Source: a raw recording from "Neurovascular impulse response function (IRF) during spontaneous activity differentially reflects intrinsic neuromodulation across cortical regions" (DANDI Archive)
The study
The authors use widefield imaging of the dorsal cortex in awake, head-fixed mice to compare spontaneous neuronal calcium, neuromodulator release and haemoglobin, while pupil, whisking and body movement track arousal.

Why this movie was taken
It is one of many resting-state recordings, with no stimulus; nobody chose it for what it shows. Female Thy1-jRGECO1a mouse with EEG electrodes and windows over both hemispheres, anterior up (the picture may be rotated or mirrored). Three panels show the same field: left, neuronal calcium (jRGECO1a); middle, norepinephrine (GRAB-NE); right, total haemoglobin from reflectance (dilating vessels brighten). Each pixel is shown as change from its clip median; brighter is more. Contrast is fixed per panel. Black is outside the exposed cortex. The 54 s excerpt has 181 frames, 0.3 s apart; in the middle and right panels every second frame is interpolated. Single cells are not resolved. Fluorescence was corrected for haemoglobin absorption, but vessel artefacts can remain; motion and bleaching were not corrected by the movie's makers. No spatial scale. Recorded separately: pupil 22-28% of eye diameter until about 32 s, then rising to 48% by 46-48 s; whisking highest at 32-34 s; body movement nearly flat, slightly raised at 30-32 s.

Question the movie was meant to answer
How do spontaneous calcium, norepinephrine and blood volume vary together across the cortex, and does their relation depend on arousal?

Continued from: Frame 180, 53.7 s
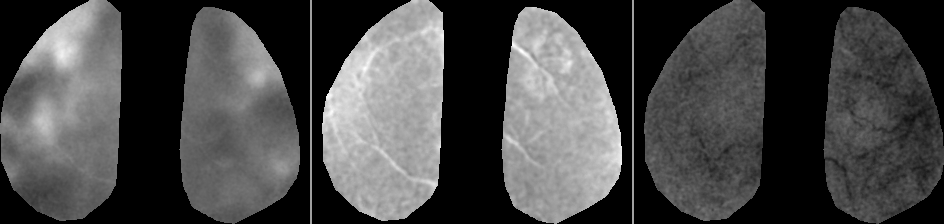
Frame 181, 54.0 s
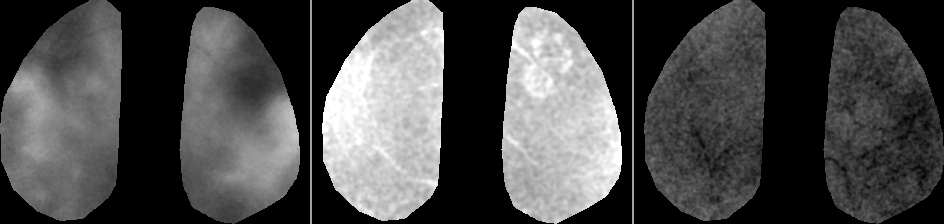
The neurons swap active areas within 0.3 s while norepinephrine signal climbs further and the vessels lose still more blood. The anterolateral neurons that had just fired, probably sensorimotor, fall silent in both hemispheres. Activity moves to lateral cortex, broadest in the posterolateral cortex of the hemisphere whose anterolateral focus had been weaker. The mirrored silence again suggests shared control through callosal or thalamic input, and shows that regional alternation outlasts the pupil dilation.

GRAB-NE brightens throughout the tissue, to about 2% above its median and nearly its 34.2 s peak, most laterally in the hemisphere opposite the deepest blood loss, while several vessel lines fade into that brighter tissue. This would fit release beyond a vessel artefact, but it is one last sample, the step is no larger than a norepinephrine-insensitive sensor can make, and the bright rings remain suspect.

Blood is now very low, too soon to reflect the new silence. Noradrenergic constriction is plausible, but blood fell first, and shared vasomotion is not excluded. Across this clip, blood follows local calcium after about a second but only moderately, and one arousal episode cannot establish whether arousal changes that coupling.

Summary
Spontaneous cortical activity, norepinephrine from widespread locus coeruleus axons and vessel tone interact here without a stimulus. Until about 33 s, with a small pupil, pyramidal neurons fired in large bursts, often mirrored between hemispheres. Activity switched between anterolateral and posterior or medial networks within 0.3 s, with the strongest posterior burst at 17.4 s and brief bilateral silences, deepest at 21.6 and 24.6 s. Blood often rose locally about a second after activity, as medially by 15.6 s and anteriorly at 31.5-32.1 s, and broader filling and emptying was superimposed. GRAB-NE declined from about 14 s, stayed mostly 1-2% below its median until 33 s and was lowest at 27-28 s, when the pupil was smallest and blood fullest.

From 33.0 s, as whisking peaked and the pupil began to dilate, GRAB-NE rose about 3.2% in 1.2 s and blood fell. The peak was brief, but GRAB-NE then averaged about 0.5% above its median. Regional bursting resumed by 34.8 s, yet whole-cortex calcium swings stayed about half their earlier size.

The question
Partly. With whole-cortex changes removed, regional blood volume follows calcium after about 0.9 s (correlation near 0.5). Whole-cortex blood follows mean calcium only weakly (0.14) and opposes GRAB-NE (-0.78), without a resolvable lag at 0.6 s sampling. Residual absorption is an unlikely main cause: a mutant-sensor control clip gives +0.25, with vessel lines, and at matched blood volume GRAB-NE is still lower at 16-33 s than before or after. The inverse relation recurs in another clip of this mouse (-0.68) but is weaker in two others. Neuronal dilation plus noradrenergic constriction would fit, but constriction should lag, so a shared arousal or vasomotor cause remains open.

Dependence on arousal is only suggested. Local calcium-to-blood coupling is similar before and after 33 s (0.45 and 0.52). Whole-cortex calcium swings shrink as the pupil widens, but another clip of this mouse does not show that, and only one arousal episode was recorded here.

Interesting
1. Vessels respond unequally between hemispheres. Blood volume varies more throughout in one hemisphere, about a quarter to a half more in most regions, and at 27.0 s its branches fill much more after comparable calcium. Differences in calcium between sides still predict differences in blood a second later, except in posterior-medial cortex. Arteriolar reactivity, resting tone or optics may differ. Moderately sure; compare calcium-to-blood response functions and arteriole diameters across sessions, including mice without electrodes.

2. Small anterolateral foci fire as mirrored pairs (33.3, 35.4 s) and fall silent together (54.0 s). Callosal or shared thalamic input could pair them. I am confident of the pairing, not its cause; silence one focus or the callosum, and image faster alongside whisker video.

3. GRAB-NE brightens most laterally in one hemisphere at 34.2 and 54.0 s, perhaps reflecting uneven release or clearance. Confidence is low: that edge was already bright at 0.0 s and varies more throughout, so expression or optics may explain it. Test with the mutant sensor in the same window and imaging of locus coeruleus axons.

